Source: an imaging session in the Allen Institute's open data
# Serotonin axons in motor cortex switch on while a mouse licks for water, and fade soon after it comes

A thirsty mouse waits as a water spout creeps towards its mouth. For five or six seconds the serotonin axons in its motor cortex stay dim. Then its tongue touches the still dry spout, and within about a tenth of a second the axons are brightening across half a millimetre of cortex. They stay bright while the mouse keeps trying. When water comes they fade within a second, by about two thirds even if the licking goes on.

Serotonin is often described as a signal for patient waiting, or for reward. In this one mouse, the axons reaching motor cortex fit neither description well. They follow licking, above all licking that has not yet paid off. The session could show this because its task became slow, which pulled waiting, trying and drinking several seconds apart.

## The circuit and the experiment

Cortex receives its serotonin from neurons in the raphe nuclei of the brainstem, whose thin axons branch widely among the local cells. In this eight-month-old male, serotonin neurons carried a green calcium indicator in their axons, delivered by an injection whose coordinates point to the dorsal raphe. Cortical neurons carried a red indicator. A two-photon microscope recorded both for 29 minutes, in a 500 µm square of primary motor cortex, 172 µm deep in layer 2/3.

The task was a brain-computer interface. After a sound cue, the brightness of one chosen cell, the conditioned neuron, drove the spout towards the mouse in nine steps. If the spout arrived within 10 seconds, a lick released water. Otherwise the trial was a miss.

For the first 24 trials the journey took about 2 seconds. Then the coupling between neuron and spout was weakened fourfold, and at trial 82 slightly more. Unless stated otherwise, the results come from these 133 slow trials, of which 103 were rewarded. The mouse could reach the spout before it had fully arrived, and usually began licking after five to seven steps. A typical rewarded trial held 5.7 seconds of waiting, then 2.5 seconds of dry licking (11 licks), then water.

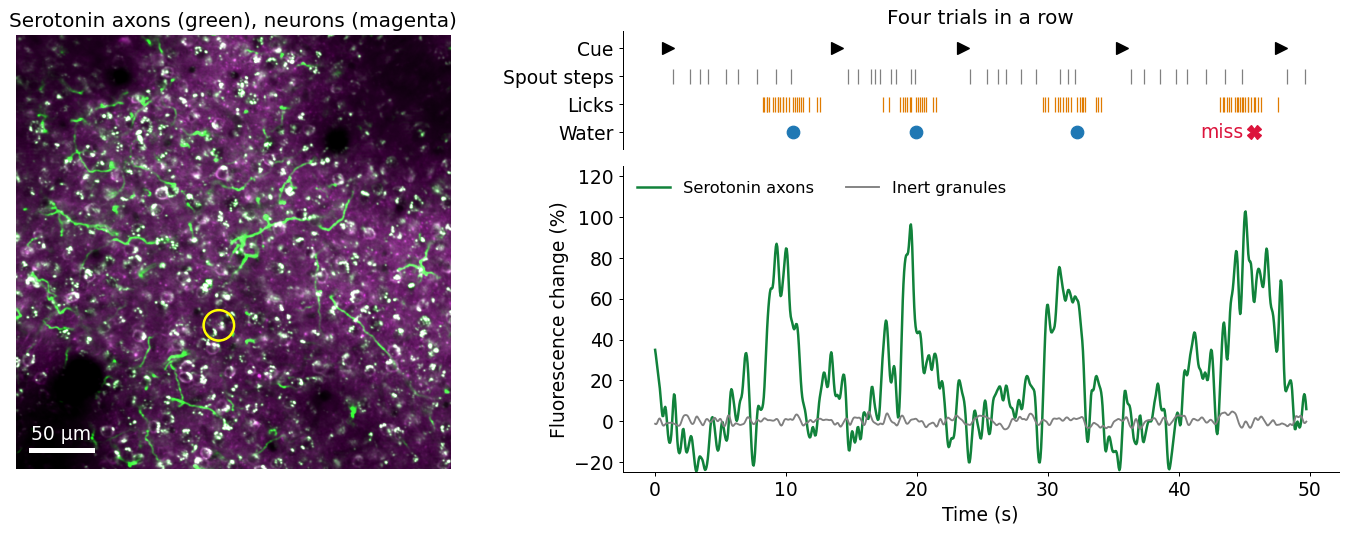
The picture shows the centre of the field, with the conditioned neuron circled. The white specks are granules that glow in both colours, probably age pigment, and serve as an inert control. The recording yields 162 clearly active neurons and 64 small sites crossed by serotonin axons, on 38 separate stretches of fibre. Single sites are faint, so the axon signal is their average, given as a percentage above rest. Rest means their usual low level during the task, which could include steady firing. The signal reports calcium in the fibres, only a proxy for serotonin release.

## What the serotonin axons signal

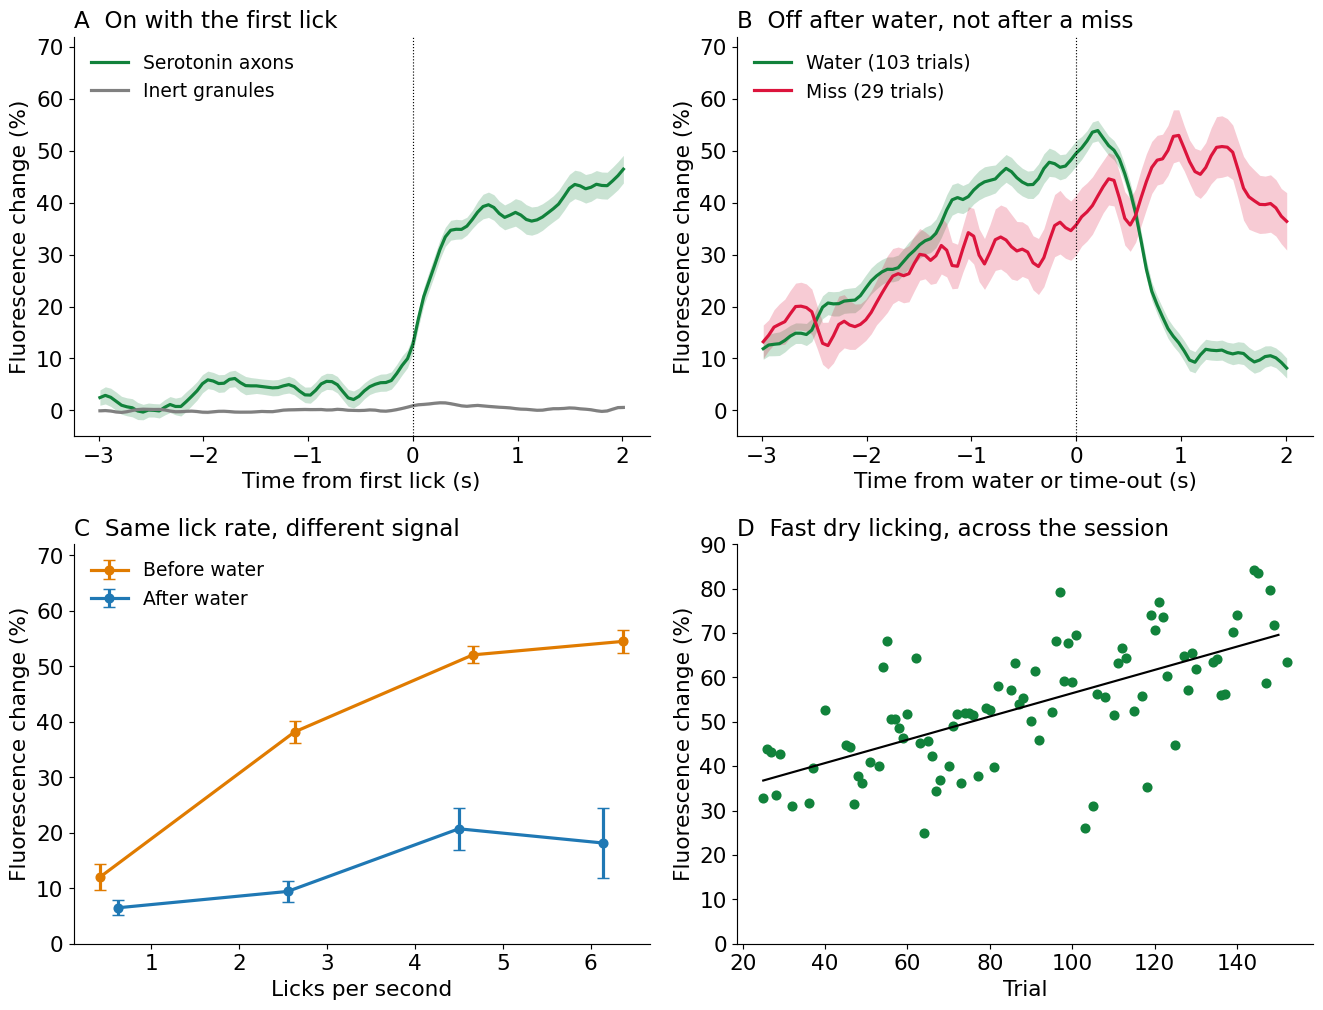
**The axons come on with the first lick.** During the wait they sat 2% above rest, although the cue had sounded and the spout was on its way. They reached half of their initial rise about 0.08 seconds after the first tongue contact, stood at 37% between 0.3 and 1 second after it, and at 45% in the last second before water (panel A; shading and bars are standard errors). The rise appeared in 100 of 103 rewarded trials. The same trace shifted at random in time never averaged more than 24% before water.

The axons followed the animal's actions closely. When the mouse paused in its dry licking they dimmed, and when it resumed they brightened. On the first slow trial the licking came later, and the axons at once stopped responding at the old reward time. Lick times alone predicted 46% of the signal's variance in held-out trials. The cue, the spout's steps and the water predicted 17%, or about a third with the spout's position added. But at the same position, six steps in, the axons stood at 1% before licking began and 30% after.

Licking also moves the brain, and movement can make a thin fibre brighter by bringing it into focus. Tissue movement alone predicted 36% of the variance, so this rival is serious. But movement should brighten some structures and dim others, and that is what the granules did: of 416 granule sites, 86 brightened, 100 dimmed, and their average changed by under 1%. Of the 64 axon sites, 60 brightened and none dimmed. Equal shifts of focus came with an axon signal of 6% during waiting and 45% during licking. Red fluorescence at the axon sites rose only 2%, too little for leakage from cortical neurons to explain the green signal.

The likely source is a rise in raphe firing, driven by the command to lick or by the touch of the spout. These two cannot be separated here. The flat wait is the surprise, because dorsal raphe serotonin neurons are known to fire steadily while mice wait for sucrose and then to burst when it arrives (Li and colleagues, Nature Communications, 2016). Those mice waited at the reward site, however. Their waiting may correspond to this mouse's dry licking more than to its earlier wait.

**Water turns the axons down, even when licking continues.** The signal held near 50% for the first half second of drinking, had lost half its height by about 0.65 seconds, and averaged 10% between 1 and 2 seconds (panel B). It fell at 54 of the 64 sites. There was little sign of a reward burst. The average rose briefly by about 6 percentage points, but the tissue jolted at the same moment. Only one stretch of fibre showed a distinct peak after water, a hint that a minority of axons behave differently.

The mouse usually slowed its licking soon after water, which explains part of the fall. Yet at similar lick rates the axons were far more active before water than a second after it (panel C). In 22 trials the mouse licked fast in both periods, at 5.1 and 4.8 licks per second. The axons stood at 50% before water and 16% afterwards, and fell in nearly all of these trials. The drop was brief. If the mouse was licking just before the next cue, some three seconds after water, the axons were back at 33%, against 10% if it was not (26 and 78 trials).

Two mechanisms could do this. Water in the mouth may briefly withdraw a drive to the raphe that stands for seeking. Or the axons may follow physical effort. Dry licks displaced the brain more than wet licks did, and allowing for that removed up to a third of the 30-point gap between them. The length of the reach does not explain it, though. Within the same 60 trials, dry licking gave 50% while the spout was far and 58% once it was near. On either account, the axons report more than the number of licks.

**The contrast between licking and waiting grows as the session goes on.** During fast dry licking the signal averaged 39% in trials 25 to 52 and 65% from trial 116 onward (panel D; rank correlation with trial number 0.68, 89 trials). The lick rate was 5.1 per second in both periods. Tissue movement increased too, and about two thirds of the trend remained after allowing for it. The step up from rest also grew by 45% in absolute brightness, but at least half of that came from a sinking floor. The axons' resting brightness fell by about 10%, more than the granules' 4%, while the brightness they reached during licking changed by 5% or so at most.

Either licking drove a slowly bleaching indicator harder, or the axons grew quieter during the wait. The first would suit a signal of effort or of uncertain success, since rewards were getting scarcer. That reading is a guess, because difficulty, water drunk and elapsed time all rose together.

## The cortex that receives the signal

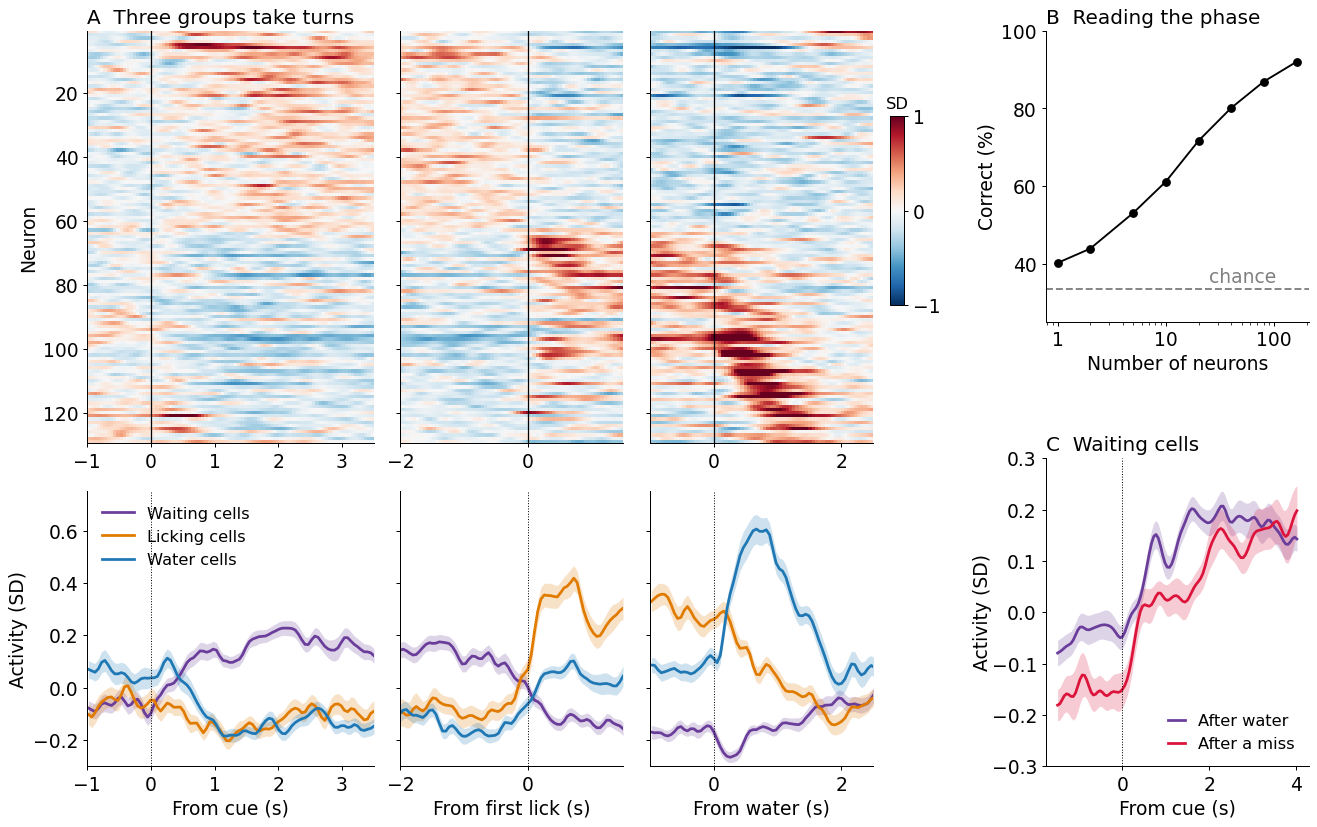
**Three intermingled groups of neurons take turns.** Of the 162 active neurons, 129 (80%) distinguished waiting, dry licking and drinking. Panel A shows them in trials that were not used to sort them, with activity in units of each cell's standard deviation (SD).

The largest group, 62 waiting cells, rose over the two seconds after the cue and fell at the first lick. These cells stretched their activity to fit the wait. Five to six seconds after the cue they were still active if the mouse had not yet licked, and back at their low level if it had. Twenty-six licking cells took over at tongue contact. Forty-one water cells then fired in sequence, most peaking between 0.3 and 1.2 seconds after delivery, in an order that repeated across separate sets of trials (rank correlation 0.66). So the cortex responded strongly to water at the very time its serotonin input was falling. The names describe timing only: waiting cells might encode posture, whisking or the withholding of a lick.

The preferences were dependable but small, typically 4 to 7% in fluorescence. They agreed between odd and even trials in 92% of the cells, and in 98% they did not depend on how much surrounding glow was subtracted. Tissue movement probably inflates the count, since about half of the inert granules also distinguished the phases. But 94 of the 129 cells remained selective after everything that covaried with movement was removed, a test that few granules survived. Each group also produced distinct calcium bursts at least three times as often in its own phase as in its quietest.

Because each cell contributes little, reading the phase of the trial takes many. From half a second of activity in held-out trials, one neuron identified the phase 40% of the time, against 33% by chance. Ten neurons reached 61%, forty reached 80%, and all 162 reached 92% (panel B). Tissue movement alone gave 69%, and the neurons still gave 79% with it removed. A plausible mechanism is that the groups receive different inputs about preparation, tongue movement and consumption, with local inhibition sharpening each handover.

**The axons broadcast largely one signal, which mirrors the waiting cells.** The neurons formed no map. Pairs within 100 µm belonged to the same group 38% of the time, against 37% by chance. Their moment-to-moment correlation was weak and fell with distance, from about 0.02 at 25 to 50 µm to 0.006 beyond 300 µm. Axon sites, though faint and noisy, were more alike and stayed so, mostly through their shared response to licking: 0.13 at 25 to 100 µm and about 0.1 beyond 300 µm. Either many raphe neurons act together, or the labelled fibres are branches of very few cells. In both cases, neighbouring neurons with opposite preferences receive much the same message.

That message rose and fell with the licking cells (correlation 0.59) and against the waiting cells (−0.59). Much of this reflects shared behaviour. With licks, task events and tissue movement accounted for, correlations of about 0.2 and −0.2 remained, where shuffled traces stayed within 0.05 of zero.

Serotonin can inhibit cortical neurons, so it is tempting to think that the axons silence the waiting cells. The timing argues against their starting the switch. The waiting cells were halfway down around tongue contact, a tenth of a second before the axons were halfway up. Tissue movement could produce so small a lead. But the cells' bursts had already thinned by more than half in the 0.4 seconds before contact, when the axons had barely begun to rise. More probably one decision to lick reaches both cortex and raphe. Serotonin might then help to hold the new state.

**A miss carries over into the next trial for about two seconds.** When time ran out without water, the axons stayed on. One to two seconds later they stood at 45%, against 9% after rewards late in the session, when nearly all misses occurred. The mouse was still licking at about three per second when lick recording paused between trials, so this probably reflects continued trying and need not be a signal of disappointment.

From trial 82 onward, the axons were at 44% in the second before a cue that followed a miss, and at 13% before one that followed water (27 and 49 trials). The cortex was likewise still in its licking state. Waiting cells rose by the usual amount after the cue but started lower, and remained 0.11 SD below normal for the first two seconds (panel C; p < 0.001). The cue also came sooner after a miss than after water, 2.0 against 3.4 seconds, which left less time to recover.

The difference faded once the spout withdrew for the new trial. The axons were back at rest within about a second of the cue, and the waiting cells had caught up by 2 to 4 seconds. The next first lick was not reliably delayed, nor was the axons' response to it reliably smaller. The previous outcome thus acts mainly as an unfinished behavioural state, with little sign of a lasting memory in these signals.

## The neuron that was meant to be in charge

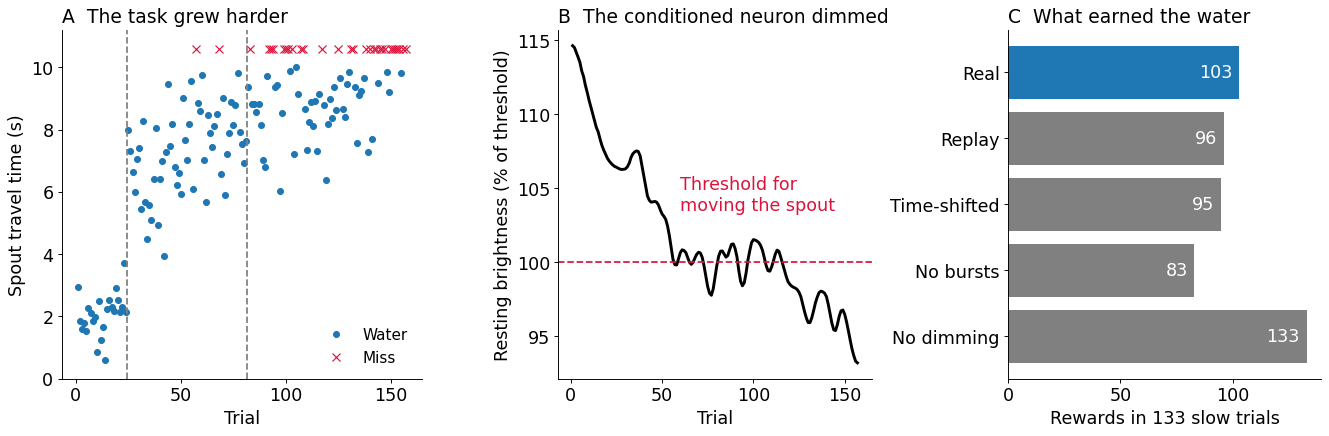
**The conditioned neuron did not rise to the harder task.** In other work with this task, mice raise the conditioned neuron's activity within tens of trials, and its brief bursts produce most of the spout's movement (Daie and colleagues, bioRxiv preprint, 2026). Here the neuron produced 6.9 detectable bursts per minute in the fast trials, 5.1 after the first weakening and 5.2 after the second. Success went from 24 of 24 trials to 55 of 57 and then 48 of 76 (panel A; dashed lines mark the two changes).

The spout moved anyway, because the threshold for moving it lay close to the cell's resting brightness, and at first below it (panel B). Ordinary flicker in the measurement crossed it all the time. In 36 of the 103 rewarded slow trials the neuron produced no detectable burst while the spout travelled.

Replaying the neuron's trace through a fitted model of the spout shows how little its bursts mattered (panel C). The replay earned 96 rewards, close to the real 103. Stretches of the trace taken from random nearby times earned 95, so the timing of activity within trials gave no measurable advantage. With the bursts removed, the trace still earned 83. Meanwhile the cell's resting brightness fell by 18% over the session and the field's by 12%, probably through bleaching or slow drift. With the cell's brightness held at its level on trial 25, the replay succeeded on all 133 trials, whereas undoing the second weakening added only about ten rewards. The late misses therefore seem to come mostly from a fading signal.

There is some evidence on the other side. In the fast trials, bursts were more frequent while the spout travelled than at other times (13 against 5 per minute), though this rests on only 18 bursts. The bias persisted after the first weakening (about 6 against 2) and vanished after the second. Small changes in firing could also hide in the noise. A larger serotonin signal on one trial was followed, if anything, by slightly less activity in the neuron on the next. The probable reason for the lack of learning is that water depended too weakly on the cell to teach the circuit anything. For the mouse, the task was close to waiting for a spout that came by itself.

## What this suggests about serotonin

This session shows a field-wide serotonin input that is low during waiting, high during unrewarded licking, and falling half a second into drinking. Beneath it, motor cortex passes activity among three groups of neurons at much the same boundaries.

Other work gives a possible use for such a signal. Stimulating dorsal raphe serotonin neurons makes mice keep poking at a depleting reward site before giving up (Lottem and colleagues, Nature Communications, 2018). The evidence is mixed, since in another study stimulation clearly prolonged waiting but slightly reduced repeated lever pressing (Taira and colleagues, Frontiers in Neuroscience, 2024).

My guess is that the branch of the serotonin system reaching motor cortex helps to sustain an action that has not yet paid off. One field in one mouse, with nothing stimulated or silenced and no measure of pupil or body movement, cannot separate that from a simpler report of effort or arousal. The two ideas do make different predictions. If the axons report effort, they should stay active when a mouse must work hard for every drop it drinks. If they report seeking, they should stay low while the water flows.

